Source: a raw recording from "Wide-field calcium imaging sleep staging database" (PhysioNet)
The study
A collection of GCaMP recordings of 12 mice at 16.81 Hz, which the authors scored in 10 s epochs as wake, NREM sleep, REM sleep or artefact.

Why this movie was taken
It is one of many recordings in the collection. This minute was picked to hold a change of scored state if there was one, not for what it shows, so it may be uneventful. The authors' scores for the six 10 s epochs are REM, REM, REM, awake, awake, awake, so the scored change is at 30 s. It is a single view of the whole dorsal cortex, live, with the front of the brain apparently up. Grey level reports the GCaMP calcium signal as the authors processed it: mid-grey is baseline, white +3.0%, black -3.0%; outside the brain is black. The movie covers 0 to 60 s in 504 frames, each the mean of 2; enlarged 4-fold, scale not recorded. Single cells are not resolved. The whole-brain mean appears to have been removed, so shared slow waves are hidden and regions can look opposed. Contrast is fixed within this movie but differs between movies. The exact GCaMP line is not given.

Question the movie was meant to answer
Does the spatial pattern or timing of cortical calcium signal differ between the scored states, and if so where and when?

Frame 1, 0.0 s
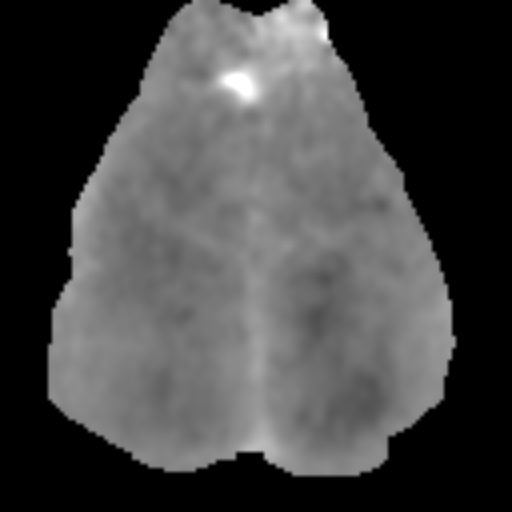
The system is the dorsal cortex of a living mouse. Frontal and motor areas lie toward the front, somatosensory cortex to the sides, retrosplenial cortex along the posterior midline, and visual cortex behind and lateral to it. When neurons fire, calcium enters them and GCaMP fluoresces more, so each patch reports the pooled activity of many cell bodies and processes.

Thalamic input, links between areas, callosal fibres and brainstem modulators coordinate these regions. In REM sleep, cholinergic drive is high while noradrenergic and serotonergic neurons are nearly silent; on waking, the latter resume firing. The experiment asks whether that switch, scored at 30 s, changes which areas are active together or when.

The cortex is now scored as REM, and most of it sits near baseline, with no strong regional contrast. Medial parietal and visual territory of one hemisphere is modestly below baseline, more so than its partner, so activity there may be briefly uneven. With the whole-brain mean apparently removed, this is relative, and brain-wide activity cannot be judged. The intense spot near the frontal midline and the pale posterior midline are probably vascular or surface signals, the latter over the sagittal sinus; persistence will test this. One frame cannot establish REM.

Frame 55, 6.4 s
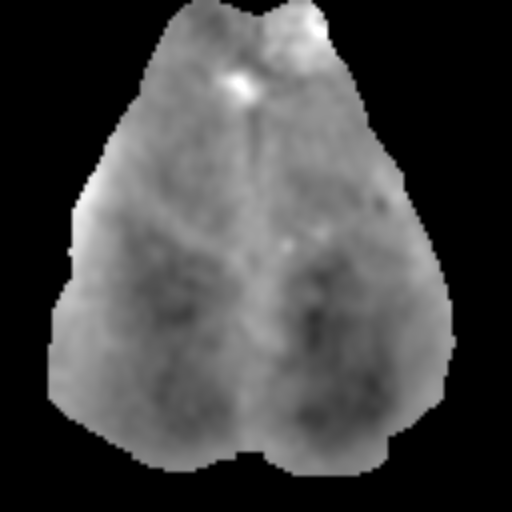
For about five seconds the cortex stays close to baseline in this scored REM period, and the one-sided parietal-visual dip from the start weakens. Then, within about a second of 5.4 s, parietal and visual cortex on both sides fall well below baseline, while frontal-motor cortex changes less and one lateral margin rises. A drop this fast on both sides would fit shared thalamic or modulatory input and callosal coupling briefly lowering posterior firing. With the mean removed, it could equally reflect a relative rise elsewhere.

A non-neuronal contribution is likely: at the same moment the sharp pale line over the sagittal sinus blurs, vessel-like lines stand out and the lateral edge brightens, as expected if the brain shifts or blood volume changes. A REM twitch could do this, but no body signal is shown. The frontal spot vanishes and returns at the same place, which favours a vascular or surface source. The change falls within scored REM, so it is not the scored awakening.

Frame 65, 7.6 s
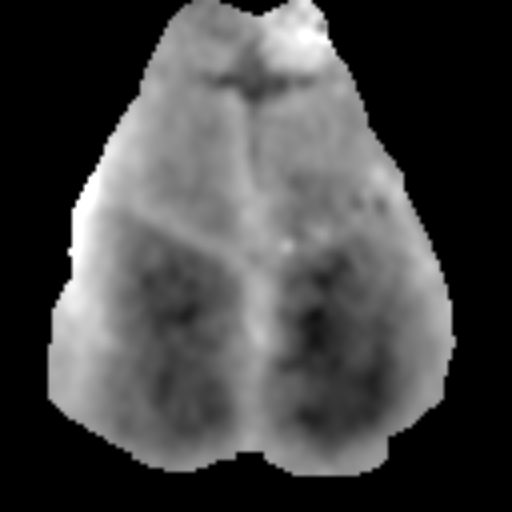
Parietal and visual cortex stay suppressed on both sides, more in one hemisphere, through a short pause. The fall that began near 5.4 s levels off at about 6.6-7.2 s, with visual cortex even easing slightly, and a second fall starts near 7.3 s, so suppression has lasted over two seconds within scored REM. Frontal-motor cortex stays near or a little above baseline, while one lateral margin and one side of the frontal pole, possibly olfactory bulb, remain high. Reduced posterior firing could do this, but so could a relative rise elsewhere.

A vascular or mechanical change accompanies the second fall. The frontal midline spot fades by 6.8 s, and by 7.3 s the same site has fallen below baseline as a cross, its arms running sideways like the veins between olfactory bulb and frontal lobe that drain into the front of the sagittal sinus (PMC4466257). Those veins may be filling or shifting. Haemoglobin absorbs GCaMP light unless already corrected for, but arterioles in REM dilate over tens of seconds (PMC7758068), probably too slowly to make these steps alone. The posterior dip also stops sharply at an oblique pale line, perhaps the coronal suture or a vessel, which weakens a purely neuronal reading.

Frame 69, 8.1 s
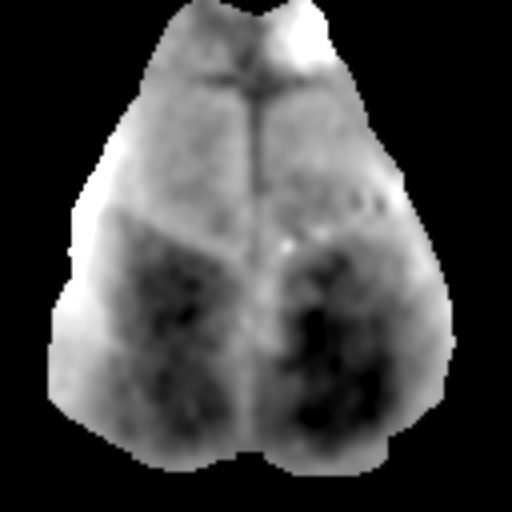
The posterior suppression deepens in a second, fast step. Parietal and visual cortex sink further on both sides, by about 0.5-1% in half a second, reaching the -3% display limit in parts of the more affected hemisphere, while frontal-motor cortex rises slightly and both lateral margins and one side of the frontal pole climb. The same patches grow stronger together, with no front crossing the cortex in this half second. Part of the contrast could still come from mean removal, which makes a rise in some regions push others down.

A step after a pause does not single out a cause: firing could fall in two stages, but the speed and the vessel changes fit brain displacement or a pressure change at least as well as blood filling. The low signal at the frontal cross now also runs backward between the frontal hemispheres, along the expected course of the sagittal sinus, and the posterior sinus line loses its pallor, falling to about baseline. That it still stands above the cortex beside it shows that uniform absorption by blood does not explain everything. Scored REM continues.

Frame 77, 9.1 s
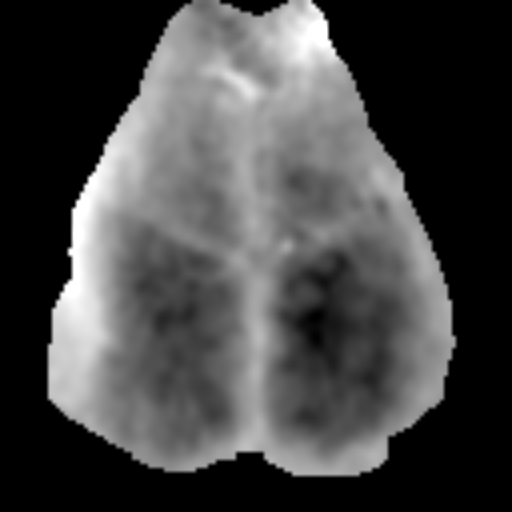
The brain probably shifts slightly under the skull as the posterior suppression turns. Between 8.2 and 8.5 s the low cross at the frontal veins and the line running back along the sagittal sinus disappear. The midline turns pale, and by 9.1 s an oblique pale streak marks the old junction. Vessels rarely change volume enough to reverse sign within about a quarter second, so movement of the veins or brain fits better than filling. A REM twitch is one possible cause, but no body signal is shown.

Recovery runs from the back of the cortex forward. Visual cortex on both sides starts rising with the jump itself, from 8.1 s; parietal cortex follows from about 8.2 s in the less affected hemisphere and 8.5 s in the other, with the frontal pole and lateral margins falling back. The medial sensorimotor areas just ahead of the oblique line do the opposite, dropping by over half a percent within the jump on both sides and staying low, more in the more affected hemisphere. Such an abrupt drop fits displacement, although the ordered delays could also reflect activity or blood changing in sequence.

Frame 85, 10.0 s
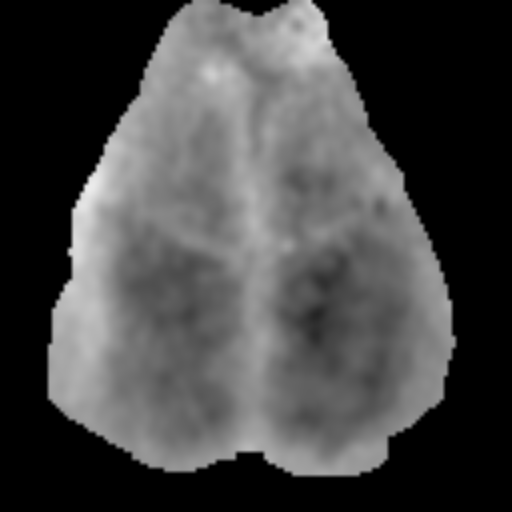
The posterior cortex keeps recovering within scored REM. Parietal and visual areas rise toward baseline on both sides, mostly by about 9.5 s and more slowly after that, while the high lateral margins and frontal pole fall back. Visual cortex stays ahead of parietal cortex throughout, as it was at the turn. GCaMP can report renewed firing within a few hundred milliseconds, so a relaxation lasting over a second probably reflects receding blood volume, gradually returning activity or both. Mean removal may tie the opposite changes together.

Recovery is uneven: the more affected parietal cortex keeps a low, branching patch around a paler island. Its shape suggests surface vessels, though a local lag in firing is possible. The sensorimotor patch ahead weakens only after about 9.0 s, later than the areas behind it, so it follows the posterior change rather than mirroring it.

At the frontal veins, the pale streak shrinks to a spot and a thin low line reappears along the midline by 9.9 s, consistent with small continuing shifts of the vessels or brain.

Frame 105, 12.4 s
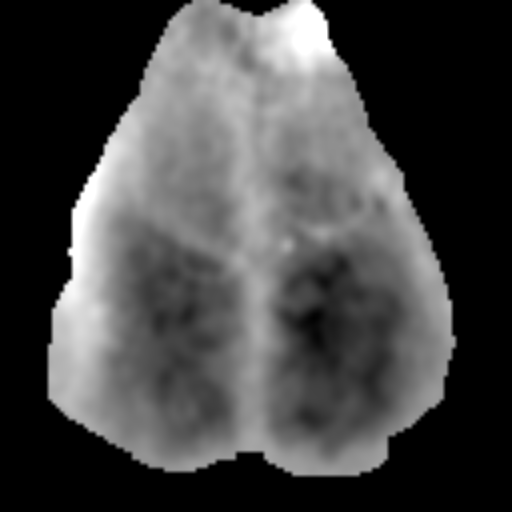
The posterior cortex enters a second suppression, still within scored REM, before recovering from the first. Parietal and visual areas hold roughly steady until about 10.9 s, then sink on both sides, fastest from about 11.2 s. Visual cortex is lowest at about 11.7 s and the branching parietal patch at about 12.1 s. The more affected hemisphere falls to about -2.5%, short of the display floor, while the opposite lateral margin and one side of the frontal pole climb to the ceiling in places.

The pattern returns in the same places with the same asymmetry, including the branching patch around its paler island. Such fixed detail favours surface vessels shaping the signal, though recurrent changes in posterior firing or mean removal could contribute. The sensorimotor patch rises slightly while posterior cortex sinks and turns down only after about 11.8 s, again trailing it. Two episodes starting about six seconds apart do not establish a rhythm.

The frontal veins follow a separate course: their low signal strengthens at 11.6 s and largely fades by 12.4 s while parietal cortex stays near its floor. Small vessel or brain movements therefore probably overlie the slower process.

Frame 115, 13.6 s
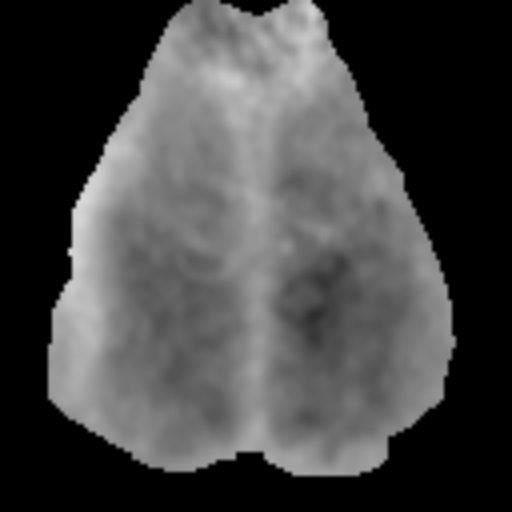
The posterior cortex comes out of its second suppression, still within scored REM, again from the back first. Visual areas begin easing from about 11.8 s, parietal cortex from about 12.5 s, and both are still below baseline at 13.6 s. The high lateral margin and frontal pole fall back with the parietal rise. No sharp step marks this recovery, which proceeds over more than a second and continues at the end of the interval, so it suits receding blood volume or gradually returning firing.

The branching patch around its paler island is again the last of the posterior areas to recover, while the sensorimotor patch ahead barely changes. That repeated order supports fixed local anatomy, probably surface vessels, shaping the signal, on top of a process that turns earlier in visual than in parietal cortex. The frontal pole's bright patch breaks into fine mottling by 13.6 s, consistent with small movement there, but the posterior cortex shows no matching jump.

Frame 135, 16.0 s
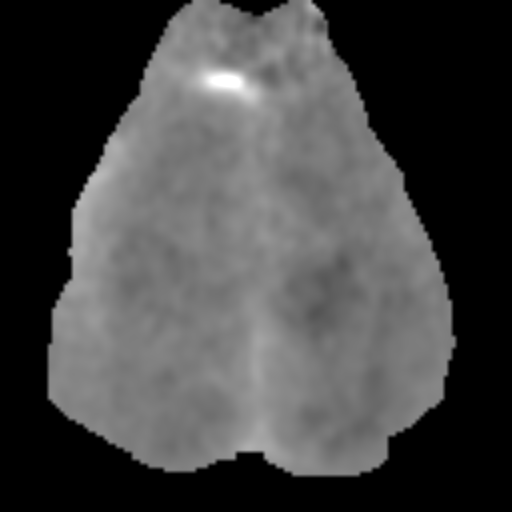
The posterior cortex completes its recovery from the second suppression, still within scored REM. Parietal and visual areas on both sides rise most by 14.0 s and sit near baseline by about 14.8 s, as the high lateral margin fades with them. The return from the floor has taken over two seconds, in keeping with blood volume relaxing or firing returning gradually, though the signal cannot separate them.

The more affected parietal cortex keeps a faint low patch in the same place to 16.0 s. Its difference from the opposite side, about 0.4%, is the same as at the start of the recording, so this is a standing local difference rather than unfinished recovery. A surface vessel or lower local activity could hold it there.

The frontal veins now change without the cortex. Their bright signal bends into the midline by 14.8 s, fades by 15.6 s with a low spot beside it, and reaches the display ceiling at 16.0 s, while posterior cortex barely changes. Paired high and low signals suggest small vessel shifts, though flow or volume changes remain possible; local cortical firing is unlikely.

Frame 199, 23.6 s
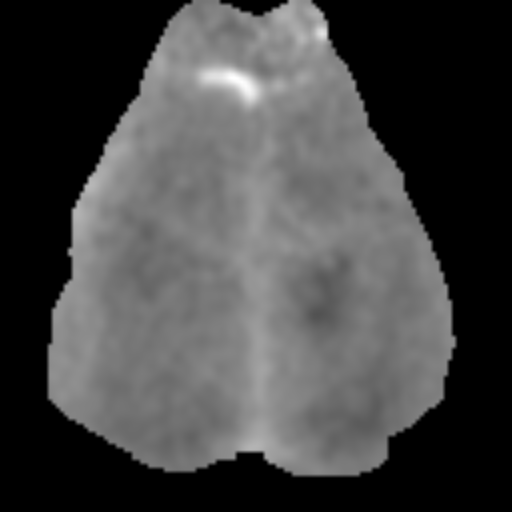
The posterior cortex drifts into a third, much weaker suppression, still within scored REM. Parietal and visual areas on both sides are slightly lower by 17.3 s, reach their lowest at about 19.5-21 s, and ease by 23.6 s. The swing is only about 0.3-0.4%, a fifth to a third of the earlier two, with no brief deep drop inside it. One lateral margin and one side of the frontal pole rise in partial opposition, so the earlier pattern returns with similar asymmetry at low amplitude.

This slow, weak course fits a modest blood-volume swing or a small change in firing, and mean removal remains possible. No abrupt step or blurred sinus accompanies it, so the pattern can appear without clear displacement. The more affected parietal patch never clears, as expected of a standing vascular or local activity difference.

The frontal vein signal keeps its bent course, fading by 21.4 s and strengthening by 23.6 s. That fixed path supports a vessel, with small shifts or changing blood content altering its contrast.

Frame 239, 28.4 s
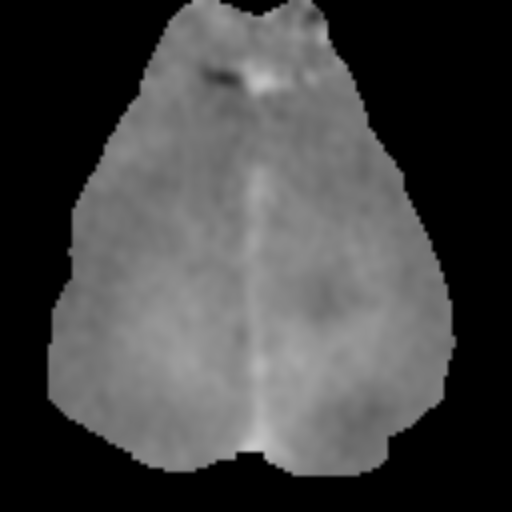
Posterior cortex leaves its third suppression and goes past it. Medial parietal and visual areas reach about baseline by 25-26 s, then rise slightly above it by 28.4 s, by up to about 0.4% on the less affected side, as the formerly high lateral margin falls below baseline and frontal-motor cortex dips a little. The earlier pattern has thus weakly reversed. In other mice, retrosplenial and visual cortex are relatively more active in REM and motor cortex less so (PMC9653484), so late-REM posterior firing is one reading; vessels narrowing, or mean removal, are others.

The low parietal patch rises with its surroundings yet stays darker than them, and lateral visual cortex behind it stays below baseline, supporting a standing local offset on top of the shared change.

The frontal vein behaves differently: between 26.0 and 26.8 s its lateral arm flips from high to low and stays low to the end of this interval, while the midline end remains paler. A shift of vessel or brain held for over a second fits best. All this precedes the scored awakening, but 10 s scoring cannot exclude an earlier arousal.

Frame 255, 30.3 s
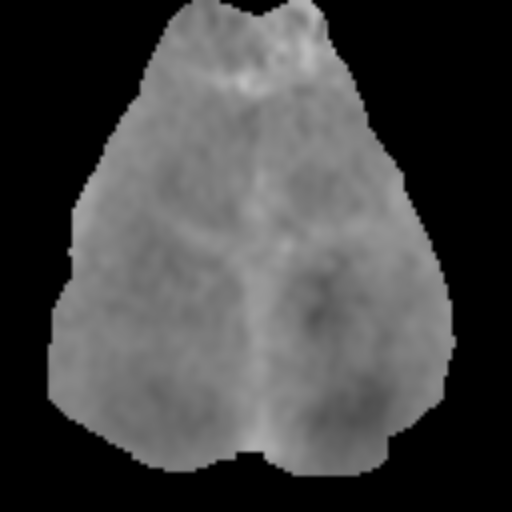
Posterior cortex loses its slight rise and begins a fourth decline just before the score changes from REM to awake. Medial parietal and visual areas start falling at about 28.8 s, cross baseline near 30 s and are below it on both sides by 30.3 s, deepest in the standing parietal patch and lateral visual cortex of the more affected hemisphere, while both lateral margins and the frontal pole rise. The decline therefore leads the scored boundary by about a second, well within the uncertainty of 10 s scoring, and it reuses the REM pattern, so it is not yet a distinct waking signature.

The sagittal sinus line blurs as oblique pale lines emerge on both sides, much as in the first suppression, so slight brain movement or a pressure change, perhaps from arousal, probably contributes. In other mice, arterioles constrict within seconds of waking from REM (PMC7758068), which would tend to unmask GCaMP light; a regional fall would then need stronger unmasking elsewhere, mean removal or lower posterior firing.

The frontal vein's low arm clears by 29.3 s. Its midline spot fades, flares at 29.5-30.0 s and collapses by 30.3 s, too abrupt and local for cortical firing.

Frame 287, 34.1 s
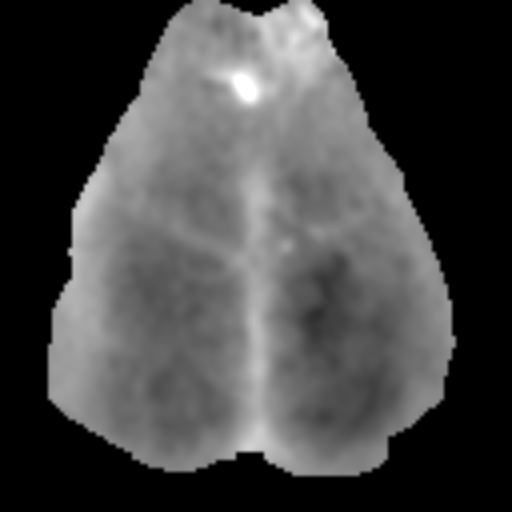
The posterior cortex continues into its fourth suppression, now in scored wake, so this pattern is not specific to REM. The fall that began before 30 s pauses from about 30.6 to 32 s, with only a slight easing on either side, then resumes: parietal and visual areas on both sides sink between 32.2 and 33.5 s and stay low at 34.1 s. It is a moderate episode, about half as deep as the first. The standing parietal patch and lateral visual cortex again go deepest, the medial sensorimotor areas dip mildly and slightly later, and the lateral margins and one side of the frontal pole rise.

The sagittal sinus line blurs as the second stage begins and partly sharpens by 34.1 s. This repeats the pairing seen in the first suppression, which suggests slight brain movement or a pressure change accompanying this stage, perhaps with blood volume following. Lower firing or mean removal could still contribute. The frontal vein flickers independently, reaching the ceiling at 32.8 and 34.1 s but not between them, so it remains a poor guide to cortical firing.

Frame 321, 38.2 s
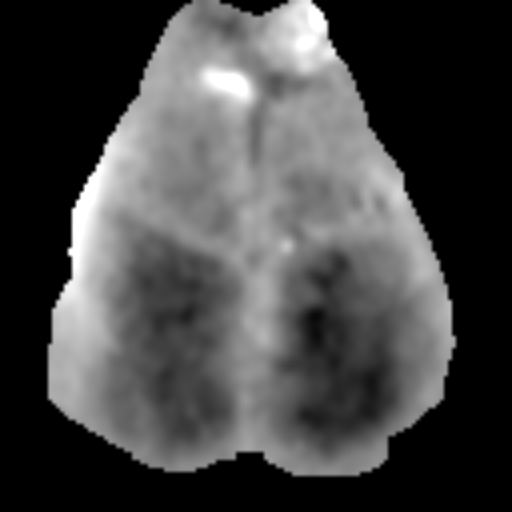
The posterior cortex enters a fifth suppression, now well inside scored wake and about as deep as those in REM. The fourth, milder episode eases only partly until about 35.4 s. Parietal and visual areas then sink gradually on both sides through 36.9 s, pause, and drop steeply between 37.7 and 38.2 s. The standing parietal patch and lateral visual cortex go deepest, approaching the display floor, as one lateral margin and frontal pole reach the ceiling. This recurrence strengthens the case that the pattern is not specific to REM.

The sagittal sinus line stays sharp during the gradual decline and blurs only with the steep drop. Slow blood filling or falling posterior firing could begin the episode, with a brain shift, perhaps from waking movement, adding the abrupt step. One frontal vein arm flips from low to the ceiling at 37.4-37.7 s, just before the drop, and its partner then turns low, which supports displacement leading the cortical step. Medial sensorimotor cortex does not sink with posterior cortex here; one side rises briefly toward baseline at 38.1 s.

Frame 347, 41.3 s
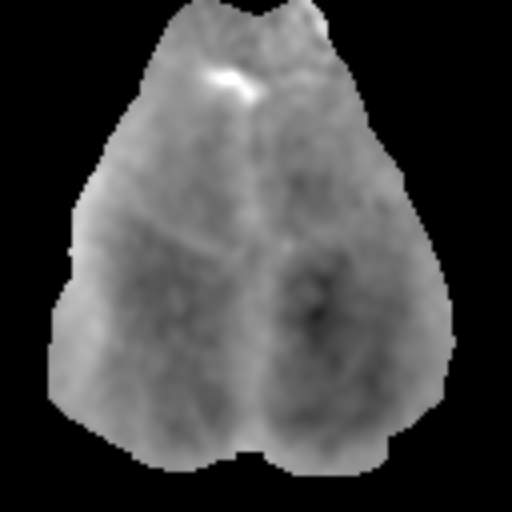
The posterior cortex passes the floor of its fifth suppression and comes roughly half to two-thirds of the way out, still in scored wake. Visual cortex is lowest at about 38.2 s, parietal cortex at 38.6-38.8 s, and medial sensorimotor cortex dips later still, at about 39.3 s. Parietal and visual areas ease slowly on both sides to 40.8 s, then rise abruptly by 41.3 s as the lateral margin and frontal pole fall back. The slow phase suits receding blood volume or gradually returning firing, and the back-to-front order repeats that of the REM episodes.

The abrupt rise looks more mechanical. As it happens, the frontal vein's bright arm, held at the ceiling since before 38.2 s, narrows and bends, the pole breaks into mottling as at 13.6 s, and small dark vessel-like spots in lateral sensorimotor cortex fade. Brain or vessels probably start settling back after being held displaced for over three seconds, perhaps by movement or straining, though rapidly resuming firing could add to it.

The standing parietal patch around its paler island is again the slowest posterior area to recover.

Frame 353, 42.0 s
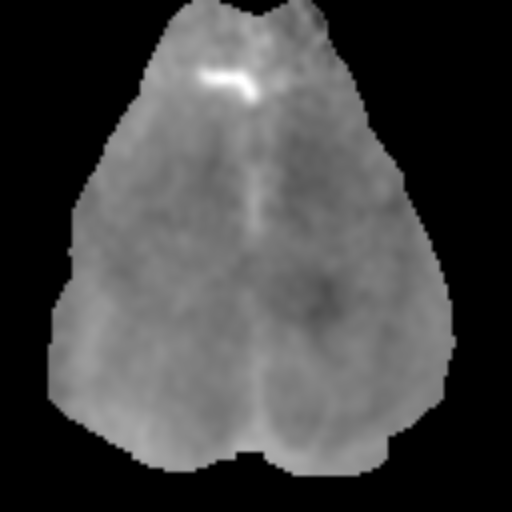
The posterior cortex finishes leaving its fifth suppression, still in scored wake. After a hitch of about a fifth of a second near 41.5 s, parietal and visual areas rise again on both sides to near baseline by 42.0 s, with visual cortex of the less affected hemisphere slightly above it. Both lateral margins and the frontal pole fall below baseline, and frontal-motor cortex dips, much as in the weak reversal at 28.4 s.

The whole rise from 41.0 s takes about one second, quick for blood volume to clear. The oblique pale line fades and the broad midline narrows to the sharp sagittal sinus line during the same rise, so brain or pressure is probably still settling back; resuming firing could add to it.

The frontal vein dims at 41.4-41.5 s, during the hitch, then regains the ceiling as the cortex rises, so it does not track the cortical signal in a simple way. The standing parietal patch shrinks to a faint remnant but persists, supporting a fixed local offset.

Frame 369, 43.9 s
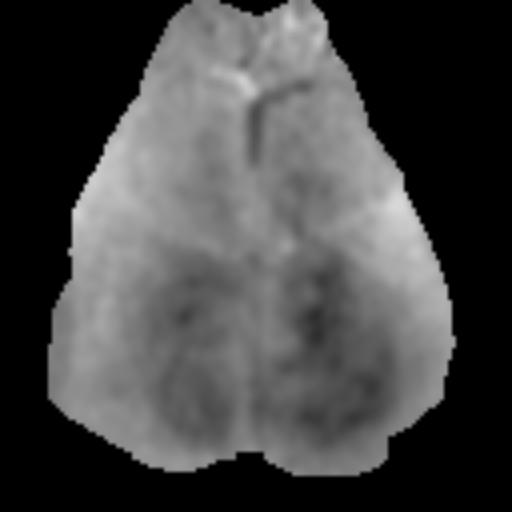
The posterior cortex enters a sixth suppression, still in scored wake and only about two seconds after leaving the fifth, and this one starts differently. The lateral somatosensory margin on the same side as the low parietal patch brightens steadily from about 42 s, before posterior cortex falls, and by 43.9 s it stands above the opposite margin, which led in earlier episodes. Medial parietal cortex dips faintly on both sides by 42.6-42.9 s, visual cortex follows by 43.3-43.5 s, and both sink steeply by 43.9 s, deepest again in the standing patch and lateral visual cortex. The parietal lead is slight.

Rising lateral firing with mean removal could pull the medial areas down, as could falling posterior firing or filling vessels. The steep step probably adds brain movement or a pressure change: the posterior sinus line loses its pale contrast by 42.9 s and returns broad and blurred at 43.9 s, as oblique pale lines sharpen and the frontal veins' low arms extend. Here the sinus change begins during the gradual phase, so movement may contribute from early on.

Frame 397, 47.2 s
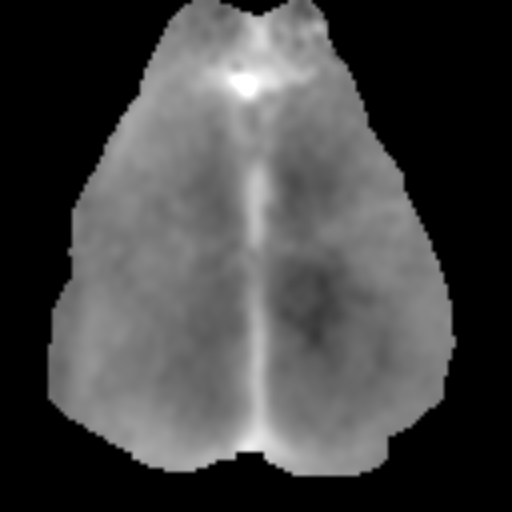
The posterior cortex reaches the floor of its sixth suppression and recovers from most of it, still in scored wake. Visual cortex is lowest at about 44.3 s and parietal cortex at 44.6-44.9 s; both then rise over about two seconds, with no abrupt closing step. That gradual course fits receding blood volume or slowly returning firing. Visual cortex nears baseline by 47.2 s, while the standing parietal patch again lags.

Medial sensorimotor cortex dips clearly on both sides but late: it sinks from about 44 s to its lowest at 46.8 s, while the areas behind it are recovering, and is only partly back at 47.2 s. The low zone thus passes from visual to parietal to medial sensorimotor cortex, as in earlier episodes but with a longer delay. A forward sequence of activity or vessel change could do this, and so could mean removal as posterior cortex recovers.

The sagittal sinus line sharpens from about 46 s as the oblique line fades, probably as brain or pressure settles; removing a falling brain-wide signal could also make it look high. The frontal vein flares at 45.0 s, turns low at 46.2 s and regains the ceiling by 47.2 s, too erratic to follow the smooth cortical recovery.

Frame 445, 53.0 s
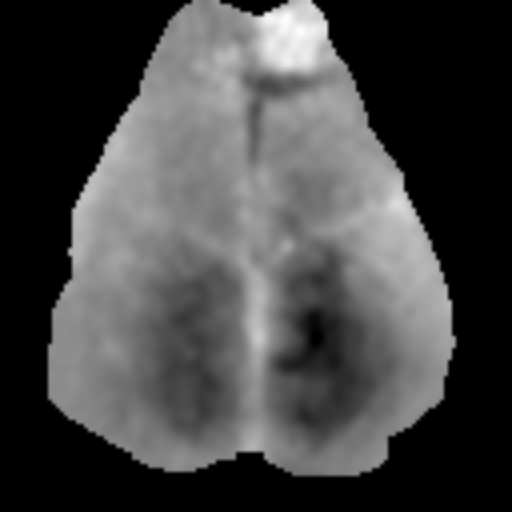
The posterior cortex finishes its sixth recovery and enters a seventh suppression, still in scored wake. Visual cortex is near baseline by 48.2 s, with the standing parietal patch still low. Parietal cortex then sinks from about 49 s, mainly around the patch, pauses near 51 s and falls fast between 52.0 and 53.0 s. Visual cortex stays near baseline until about 51.8 s and joins only the fast fall, so parietal cortex now leads.

The patch also changes form. From about 50 s the branching low around a paler island gives way to a low centre slightly farther back with arms radiating from it. Either different vessels now shape the signal, the brain has settled in a slightly different position, or the active areas have changed; a single fixed offset no longer fits.

The fast fall coincides with a broader sagittal sinus, oblique pale lines on both sides and a low frontal vein arm, so brain movement or pressure probably adds to it. The frontal pole brightens from about 49 s, whereas the lateral margins rise only from about 52.3 s, and medial sensorimotor cortex lightens as posterior cortex sinks, so at least two processes probably overlap.

